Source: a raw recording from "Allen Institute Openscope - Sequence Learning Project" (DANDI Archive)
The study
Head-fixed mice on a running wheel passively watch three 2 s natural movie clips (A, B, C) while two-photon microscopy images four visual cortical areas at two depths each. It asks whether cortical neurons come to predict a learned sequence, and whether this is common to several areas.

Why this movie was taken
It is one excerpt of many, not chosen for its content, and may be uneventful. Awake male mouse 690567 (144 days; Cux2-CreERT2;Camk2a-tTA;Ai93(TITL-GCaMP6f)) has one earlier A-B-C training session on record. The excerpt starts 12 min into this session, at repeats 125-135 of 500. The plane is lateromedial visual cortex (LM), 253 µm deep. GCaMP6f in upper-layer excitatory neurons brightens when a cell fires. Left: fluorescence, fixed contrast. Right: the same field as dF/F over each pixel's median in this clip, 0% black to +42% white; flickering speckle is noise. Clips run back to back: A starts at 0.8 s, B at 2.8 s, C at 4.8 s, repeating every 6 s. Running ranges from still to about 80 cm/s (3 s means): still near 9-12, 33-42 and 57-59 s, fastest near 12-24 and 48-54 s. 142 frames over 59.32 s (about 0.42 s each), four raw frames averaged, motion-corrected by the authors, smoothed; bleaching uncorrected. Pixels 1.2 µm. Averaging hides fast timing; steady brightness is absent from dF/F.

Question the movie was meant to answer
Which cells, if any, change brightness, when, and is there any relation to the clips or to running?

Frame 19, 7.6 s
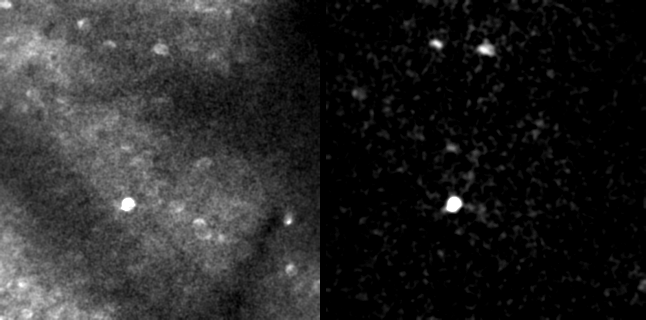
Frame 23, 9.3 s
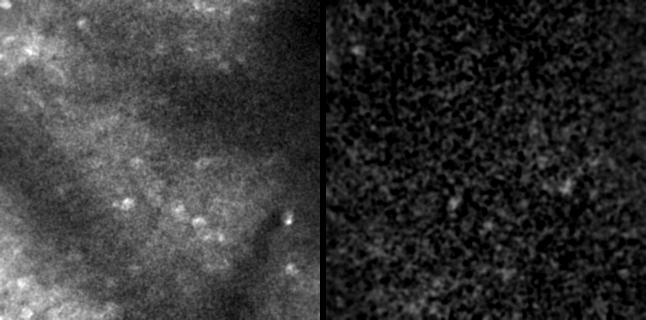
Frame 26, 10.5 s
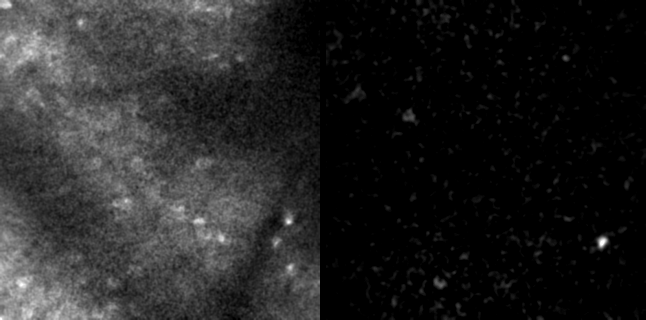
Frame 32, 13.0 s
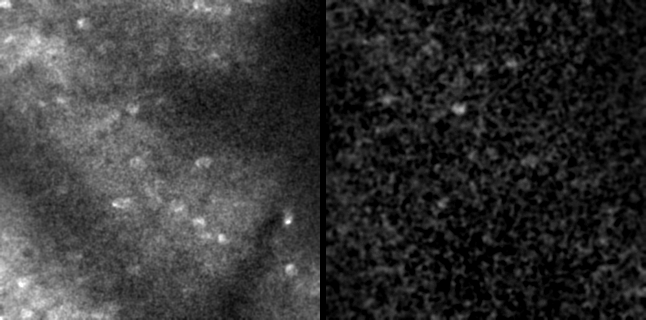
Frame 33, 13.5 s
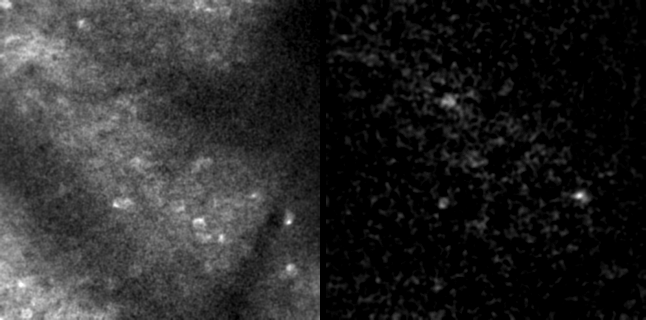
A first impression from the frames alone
The right member of the touching pair fires around all three running-to-stillness transitions, so it may track slowing or stopping and not clip A. Frames: this soma is strong at 7.1-8.8 s and 30.7-32.4 s, brightens again weakly at 33.7 s, and brightens at 57.6 s. The background gives stillness from about 9, 33 and 57 s, so every listed event lies within roughly 2.5 s of a stop. The clip phases disagree: two episodes fall around C-to-A or in A, while 33.7 and 57.6 s are 0.8-0.9 s into B. This weakens the summary's reading that the cell prefers the C-to-A change. Established: many mouse visual cortical neurons are modulated by locomotion and arousal. Inference: a deceleration, stop or arousal-decline signal explains these times better than clip identity.

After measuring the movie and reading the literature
Neuron active near three stops; cause undecided
One visual-cortex neuron lit up three times in a minute, each time within a few seconds of the mouse stopping, but the three stops also fell at the same point of the repeating movie, and one stop in a later session, in what is probably the same cell, passed without a response, so stopping is not shown to be the cause.

First, what could not be tested: the claim needs a fine speed trace with many stops spread over all clip phases, plus pupil. None is available. The one extra stop available came out against it.

The transients themselves are real. The right soma has its own footprint and timing, and shows three episodes in the minute: two large (7.2-9.7 and 30.7-32.8 s, the second with a small tail at 33.7 s) and one weak, single-frame event at 57.6 s. Motion and crosstalk do not account for them. All three lie within 2.6 s of a nominal stop.

The cause is undecided. Speed was averaged over 3 s, and the large events begin in bins of rising mean speed. The stops are 24 s apart, exactly four A-B-C cycles, so each follows A onset by 2.2 s: this one-minute excerpt aliases stop and clip. Four-frame averaging hides sub-0.4 s order. Excerpting and binning could thus produce the apparent stop locking; they could not produce the transients, although display clipping flattens their peaks.

Clip A alone is not enough: 8 of 10 A windows are flat. In a session three days earlier, with no running, 0 of 10 A windows respond in the matched soma, while its left neighbour rises in 8 of 10 B windows. A clip response gated by running is still possible.

Chance is a serious but not decisive rival. A cell matching all three stops appears in 33-39% of shuffled fields of 46 cells. Yet a cell matching all three with no stray event appears in only 3.3% (9-10% with a wider window), and at fixed clip phase the true alignment ranks first of ten shifts. With a 1.5 s window or a z 5 threshold the match breaks. The window was chosen after the fact.

One day later the matched soma shows nothing at the stop near 3-6 s and fires once, deep in stillness, at 30.7-32 s. Local correlation at the pair is 0.89, but the pair is faint there and the flash lies between the expected centres, so identity is likely, not proven.

I give chance plus alias 50%, gated clip response 25%, slowing or stopping 20%, artefact 5%. All of this concerns one neuron in one mouse. Diverse running tuning in LM is known (PMC8967903) and state dependence of movie responses is known (PMC9481246); a stop transient would be the only new part, and it is not shown. No paper on this dataset was found.

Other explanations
1. Clip response (A or C-to-A) with large trial variability or gating by state, about 25%. For: both large events fill A windows (0.76, 0.43). Against: the other 8 of 10 A windows average -0.06 to 0.02, including running ones at 12.8, 18.8, 24.8, 48.8 and 54.8 s; 0 of 10 A windows respond in rec_16015468, where the mouse is still (-0.02 to 0.04). The measurement can see clip following: the left soma there rises in B in 8 of 10 cycles (B means 0.10 to 0.87; negative in two). Stillness may gate R off.
2. Slowing, stopping or falling arousal, about 20%. For: 3 of 3 here with no stray event. Against: 0 of 1 in rec_16015500; a mid-stillness event there; large events start in bins of rising mean speed; slowing from 62 to 39 cm/s near 24 s gives no event. Bins of 3 s could hide brief slowing.
3. Crosstalk, motion or focus, about 5%. Against: separate footprints, opposite timing, whole-soma shape, small shift. For: frame 75 as above.

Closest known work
Nearest: PMC8967903 (opened, passages read). Same area included (LM), two-photon, running; neurons positively, negatively and non-monotonically tuned to speed. Differs: speed tuning, no stop-aligned cell in passages read. What is left as new would be a transient at stopping, which is not established here.
PMC9481246 (opened, passages): behavioural state alters the similarity of responses to repeats of a movie; population spikes, no stop alignment in the passages.
PMC8397750 (opened, passages): V1 responses to repeated movies are sparse episodes with gain varying across weeks; V1, and time-locked.
PMC11281783 (opened, passages): cholinergic axons aligned to locomotion onset and offset, binary state signal; axons, not cortical somata.
PMC11289260 (opened, passages): V1 dynamics differ between stationary and running trials; no stop alignment in the passages.
PMC5030095 (opened, no match for the words sought). PMC5289925 (abstract only): running modulation stable in most neurons, plastic in less active ones.

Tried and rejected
Crosstalk and xy motion: rejected as the source. Clip A as sufficient drive: rejected. Template correlation as a finer running proxy: r = -0.41 with 3 s speed, too weak. Field-wide stop burst: not seen, still bins have 3, then 0, 2, 4, then 2 onsets across 46 cells. Silence in other sessions as loss of sensitivity: at full amplitude a 0.28 event is caught in 91-94% of frames, but if the cell were attenuated to 30% a 0.71 event would be caught in only 48-63%, so silence is weaker evidence if the plane missed the soma. Threshold and window sweep: result unstable. My first draft called the match chance-level; a check did not support so firm a statement and I withdrew it. A check failed and was rerun.

